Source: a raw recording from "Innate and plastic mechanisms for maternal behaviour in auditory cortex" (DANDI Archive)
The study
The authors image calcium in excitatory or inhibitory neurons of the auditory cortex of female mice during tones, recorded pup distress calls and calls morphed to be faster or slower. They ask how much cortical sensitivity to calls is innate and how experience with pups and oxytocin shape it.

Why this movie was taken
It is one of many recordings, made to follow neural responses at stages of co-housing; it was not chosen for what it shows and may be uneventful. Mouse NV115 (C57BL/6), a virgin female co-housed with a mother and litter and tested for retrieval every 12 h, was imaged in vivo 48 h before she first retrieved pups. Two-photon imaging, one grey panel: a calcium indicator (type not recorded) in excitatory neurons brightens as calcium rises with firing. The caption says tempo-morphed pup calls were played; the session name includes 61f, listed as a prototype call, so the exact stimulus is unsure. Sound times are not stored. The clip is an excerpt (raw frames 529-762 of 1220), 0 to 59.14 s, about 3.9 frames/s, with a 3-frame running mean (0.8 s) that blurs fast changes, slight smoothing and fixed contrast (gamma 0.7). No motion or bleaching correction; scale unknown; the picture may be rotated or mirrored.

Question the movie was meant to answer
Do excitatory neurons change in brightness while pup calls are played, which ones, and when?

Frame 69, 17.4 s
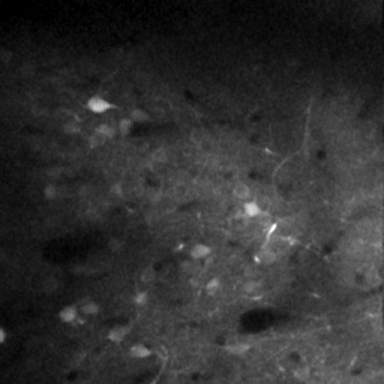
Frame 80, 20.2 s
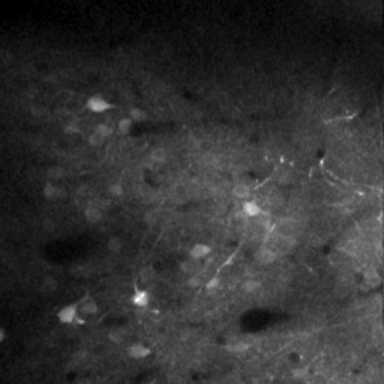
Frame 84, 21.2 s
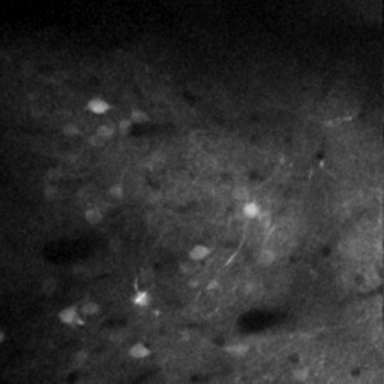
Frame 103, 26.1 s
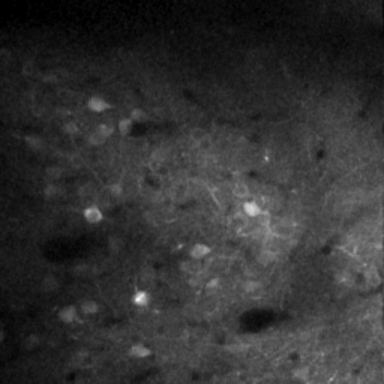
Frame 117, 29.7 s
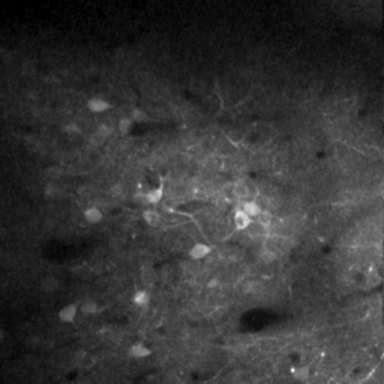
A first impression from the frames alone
A set of dendritic fragments with no visible soma lights together near 17 and 57 s, and partly near 37 s. Seen: the notes match one thick dendrite at 17 and 57 s, but several other structures return with it in the same places. At 16.9-17.4 s and 57.3 s these include the spot at the dendrite's far end, a branch cluster on its outer side, a spot beside the central soma and a short process above the vessel. At 37.1-37.4 s the central spot, the short process, the outer branches and a spot near the same far end are lit again, although the thick segment looks different. The episodes are about 20 s apart. Inference: this may be one hidden neuron's tree cut at several points, or a small set of cells sharing input. The spacing might reflect a repeated stimulus, but three events, one of them partial, could be chance. The central spot also lights alone near 23-26 s and 50.7 s, so membership is not strict.

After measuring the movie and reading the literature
Scattered dendrite fragments form two units, not one
Pieces of nerve-cell branches that seem to light up as one group in a mouse's hearing cortex behave as two units, one pair lighting five times and another group only twice, probably slices of different neurons, and no link to the pup calls could be tested.

What cannot be tested comes first: there is no depth stack to trace these pieces and there are no sound times. Tree identity and any link to pup calls are therefore inference or unknown.

The first reader saw dendrite pieces light together near 17 and 57 s and partly near 37 s. The flashes are real. The grouping needs splitting.

The spot by the central soma and the process above the vessel, 93 pixels apart, share five of five events, with onsets within half a frame. Among 265 process spots in the field they alone were active in all five windows. They still correlate at 0.82 when the two joint events are removed, and at 0.88 in a second recording. So the central spot does not light alone, as the reader thought.

The thick dendrite, its far-end spot and two further spots light together at 17 and 57 s, and all four stay below threshold at the other three events. At 37 s a neighbouring thin dendrite is lit instead. This second set rests on two events. Its members are not steadily coupled between them and do not recur as a set in two other recordings of this mouse. The outer branches fit neither set cleanly. Of 19 spots active at 17 s, only six returned at 57 s, so no whole ensemble is replayed.

The plainest account is that the plane cuts at least two neurons at several points, with their cell bodies elsewhere. The thick dendrite and far-end spot lie on one line past the round neuron, which stays dark in both events though the same measurement catches it firing in another recording; its own trunk diverges from the thick dendrite. Coupled cells remain a serious rival, since many distant pairs in this field keep their coupling.

Could the processing have made this? The three-frame running mean smooths traces and raises correlations, but the time-shifted controls carry the same smoothing. It limits onset times to about a frame. The clip covers 234 of 1220 raw frames, so event counts are small and the 20 s spacing may simply reflect the window; the intervals show no significant period. A single plane is exactly what makes one tree look like separate spots. Drift is under a pixel, but my focus check sees only large shifts.

Correlated branches of one neuron are established (PMC6974354), as is grouping disconnected pieces by correlation (PMC12121936). The source paper could not be opened. What remains is a caution: distant fragments should neither be counted as separate cells nor pooled because they coincide twice.

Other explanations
1. One hidden neuron for all pieces (reader's first idea): about 0.04. For: joint events, 2 of 2 set A events. Against: 3 of 5 set C events without set A; far-end spot to central spot onset lags about 2.5 frames both times.
2. Each set is several cells sharing input: about 0.20. For: 37 of 150 high-r distant pairs in the field also repeat in rec_15980711, so stable coupling is common and correlation cannot tell a tree from coupled cells. Against: within-set onsets agree to 0.5 frame (C) or 1.5 frames (A).
3. Sets A and C coupled, or sound-locked: about 0.06. For: 2 of 2 set A events fall within 3.5 frames of a set C event, circular-shift p 0.034, unadjusted, on events chosen because they coincided. Against: no significant period; thick dendrite and central spot r -0.09 in rec_15980711.
4. Thick dendrite is the silent round neuron's trunk (dendritic-only event): about 0.04. For: courses overlap within 1-2 px at y 236-248. Against: they part above (x 274 at y 224; trunk about 269 at y 228).
5. Focus shift: about 0.04. Vessel-shape score 0.984 (17 s), 0.971, 0.960, 0.975, 0.968 (57 s), median 0.979, and r with the fragment traces only -0.13 to 0.13. But this check is insensitive: a 1 px shift still scores 0.988 and another recording 0.994, so it excludes only large displacement. Better evidence: three solo set C events, and rise-and-decay traces. In-plane drift is under 1 px.

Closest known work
Nearest opened: PMC6974354 (passages read): tuft branches of one layer 5 neuron in V1 correlate at r 0.92, under 3% of transients branch-specific. Same: separated pieces flash together at similar r. Differs: identity proven there by sparse labelling and stacks; another area.
PMC12121936 (passages read): one neuron can appear as disconnected, distant ROIs; groups them by correlation, threshold 0.8. Same logic; axons in CA1.
PMC6664352 (passages read): review of dendritic signals, no matching case seen.
PMC8387235 (passages read): co-housed virgins, photometry; no dendrite imaging in passages read.
PMC9233502 (not opened, abstract only): tuft and basal dendrites in auditory cortex after fear learning.
Left as new: nothing general; only the assignment of these fragments in this mouse.

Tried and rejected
Periods of 10, 13.5, 20, 26 and 78 frames and a scan: the 26-frame phase fit (R 0.93) looked striking but the scan gave p 0.21. A ~13.6-frame rhythm in whole-field brightness in this movie is not linked to the sets. Left-edge soma as the set A cell: r 0.79, but active near frame 205 with set A silent. Outer branches as a set A member: dropped after a check. Vessel shape as a focus control: kept only as a coarse check, a check.

